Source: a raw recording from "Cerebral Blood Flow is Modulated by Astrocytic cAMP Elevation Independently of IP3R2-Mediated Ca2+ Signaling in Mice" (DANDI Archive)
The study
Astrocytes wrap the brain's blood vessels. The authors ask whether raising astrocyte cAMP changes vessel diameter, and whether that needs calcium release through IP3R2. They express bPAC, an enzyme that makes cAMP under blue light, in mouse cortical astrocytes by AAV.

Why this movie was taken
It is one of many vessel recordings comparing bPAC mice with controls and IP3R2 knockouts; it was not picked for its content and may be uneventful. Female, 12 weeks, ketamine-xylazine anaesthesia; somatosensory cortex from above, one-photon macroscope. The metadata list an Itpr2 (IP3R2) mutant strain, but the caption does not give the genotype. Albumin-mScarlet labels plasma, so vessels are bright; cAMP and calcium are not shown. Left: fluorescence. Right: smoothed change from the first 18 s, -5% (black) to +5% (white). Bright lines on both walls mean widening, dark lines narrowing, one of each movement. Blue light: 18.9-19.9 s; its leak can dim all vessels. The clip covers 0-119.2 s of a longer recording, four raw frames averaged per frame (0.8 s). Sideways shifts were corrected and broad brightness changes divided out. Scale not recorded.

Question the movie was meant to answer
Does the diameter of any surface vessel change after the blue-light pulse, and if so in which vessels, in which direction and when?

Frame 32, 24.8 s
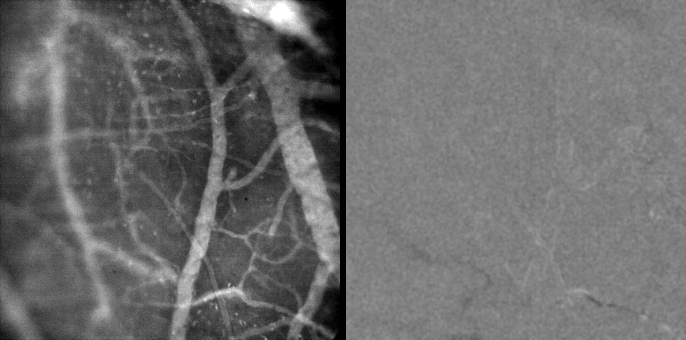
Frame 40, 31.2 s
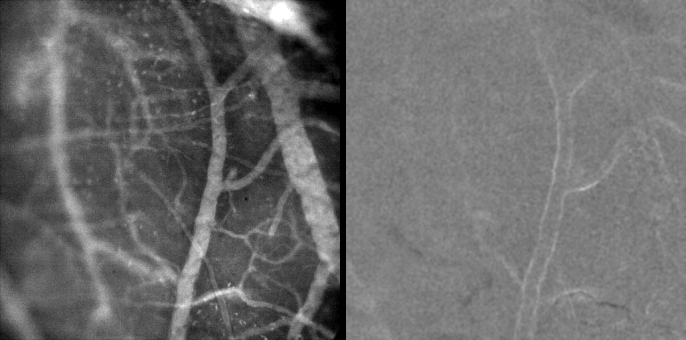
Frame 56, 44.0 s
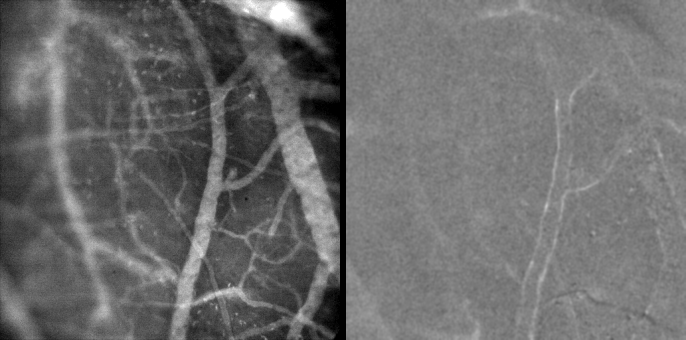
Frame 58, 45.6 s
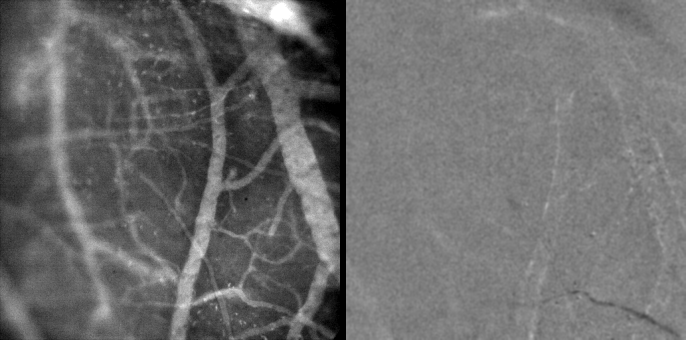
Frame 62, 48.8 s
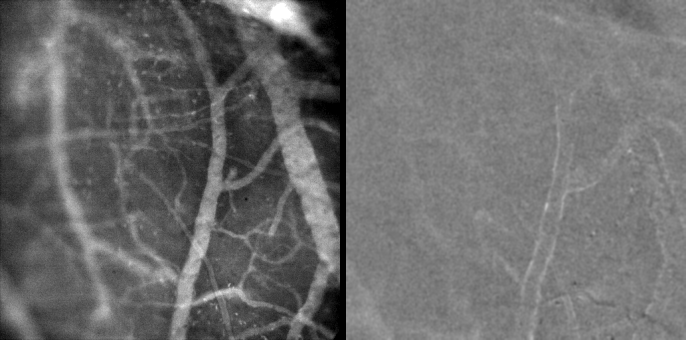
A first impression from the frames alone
One arterial tree dilates after the pulse while the large neighbouring trunks hardly change. Paired bright wall lines emerge at 24-27 s, become strong by 31-44 s (trunk about 6.6% wider at 40.0 s in my notes, against about 1.5% baseline swings) and decay by about 84 s. The right-hand trunk gains only about 1% and the upper left trunk nothing. Such selectivity fits relaxing smooth muscle rather than passive filling or focus. Inference: astrocyte cAMP, a direct effect of blue light on vessels, or a large spontaneous event could each cause it. Genotype is unknown.

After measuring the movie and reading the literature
Brain artery tree widens after blue light
In one trial in one mouse, a probable artery and its branches on the brain surface widened by roughly 5-6% starting about five seconds after a flash of blue light and relaxed over about a minute, while most neighbouring large vessels barely changed; the cause was not tested, and five comparison recordings gave no clear repeat.

Whether the light or cAMP caused this widening is untested here. There is one trial, 18 s of baseline, no cAMP signal, no stated genotype, and no control shown to contain a reactive artery.

What is seen is clear. All 7 measured segments of one branching vessel widen after the pulse. The trunk gains 5-6% at 32-45 s, peaks near 7% at 40 s, and has baseline noise below 1%. Seven trunk stretches agree, and the trunk result holds at 4.4-6.2% under six threshold choices. Both trunk walls move outward. The branches also widen, but one wall supplies most of the change and the amount depends on the threshold. Three of 5 neighbouring vessels are nearly still and 2 of 5 gain 2-3% slowly. Widening is clear about 5 s after the pulse and fades in waves by about 84-90 s.

The processing is unlikely to have made the trunk change: shift correction cannot push both walls outward, and averaging cannot create a minute-long response. An injected widening is recovered at about 85%. Excerpting matters more, since it removes the longer baseline needed to judge chance.

The tree is probably an artery, because it tapers with branching, appears to cross the wide mottled trunk, and alone shows a strong change of calibre. That is inference.

The comparisons do not settle the cause. None of five other movies clearly repeats it. Among four bPAC recordings, one is equivocal, with a 2% rise in one arm and a vessel whose apparent 4-6% widening is confounded by dimming of its lumen; one shows arteries narrowing. If that dimming vessel is counted, windows elsewhere reach 5.5%, equal to the 5.4% here; without it the largest is 3.2%. In the control, 5 of 5 vessels stay flat, but none shows the strong slow swings of the probable arteries in another movie, so this is weak evidence. Blue light alone can dilate arteries and spare veins, and an LED dilated arterioles in awake controls.

Astrocyte cAMP remains the best single explanation at about 50%, with a spontaneous event at about 30%. The source title already states that astrocytic cAMP modulates blood flow independently of IP3R2 calcium; its text could not be found. The nearest paper opened reports raised cortical flow after light-made astrocyte cAMP, with none in naive mice. This movie is one example of the intended effect. A side-branch lead over the trunk is not established, because its interval reaches zero.

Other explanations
1. Large spontaneous arterial event coinciding with the pulse (about 30%). For: swings of several percent in 16130173, including +3.2% unrelated to light, and about 0.09 Hz waves here; only 18 s of baseline; no clear repeat. Against: about 1.7 times the largest window in vessels with steady brightness, and the onset time.
2. Light acting directly on vessel muscle, or heat (about 12%). For: blue light dilates surface arterioles and not veins in naive mice (PMC5290324). Against: 5 of 5 control vessels stay flat, but this is weak because none is a proven reactive artery and delivered power is unknown.
3. Arousal or visual response to the LED (about 6%). For: controls dilate to an LED when awake (PMC10487464). Against: anaesthetised, slow rise.
4. Focus, motion, bleaching or processing artefact (about 2% for the trunk). Shift correction cannot make both walls move outward. Division by a broad brightness field cannot easily make a narrow reversible two-wall change, and fixed and moving thresholds agree in the trunk. Averaging four frames limits timing to 0.8 s but cannot create a change lasting 60 s. Excerpting is the real weakness: frames 231-830 of 1600 leave 18 s of baseline. Branch amplitudes and the slow 2-3% changes in neighbours could be partly artefact, because they depend on threshold or drift.

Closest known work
Nearest opened: PMC12554215 (passages read): a red-light cyclase, DdPAC, in cortical astrocytes raises cortical blood flow in anaesthetised mice, with no change in naive mice. Same: light-made astrocyte cAMP and a vascular response. Differs: flow by diffusing wave spectroscopy, not vessel width. Left over here: one vessel-by-vessel example, which the source paper was designed to provide, so nothing is claimed as new.
Source paper (Vittani et al. 2024; not in PMC, not opened; title read in the record): same experiment and general result.
PMC10487464 (passages read): same albumin label and thinned-skull macroscope; blue LED dilates arterioles equally in Optoa1AR and control mice when awake. Differs: Gq calcium actuator, awake.
PMC5290324 (passages read): blue light alone dilates surface arterioles and not veins in naive mice. Differs: fibre-delivered light.
PMC4468581 (passages read): astrocyte ChR2 raises flow with 0.7 s onset, faster than here.
PMC7481125 (passages read): sensory-evoked dilation spreads upstream along pial arteries.

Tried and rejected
Initial constriction (21-23 s): similar to a pre-light dip. Increased vasomotion after light: residual SD 0.62 before, 0.91 at 40-80 s, 0.77 later, not convincing. Flickering small vessel at lower right: brightness varies before and after light, no interpretable width response. My earlier claim that this event exceeds every window elsewhere: withdrawn, because it depended on leaving out one vessel. Side-branch lead: not established, the intervals reach or cross zero for all three trunk segments. Using the control as a firm negative: withdrawn, because no control vessel shows clear arterial reactivity. Same-mouse repeat: the field has no matching arterial tree.

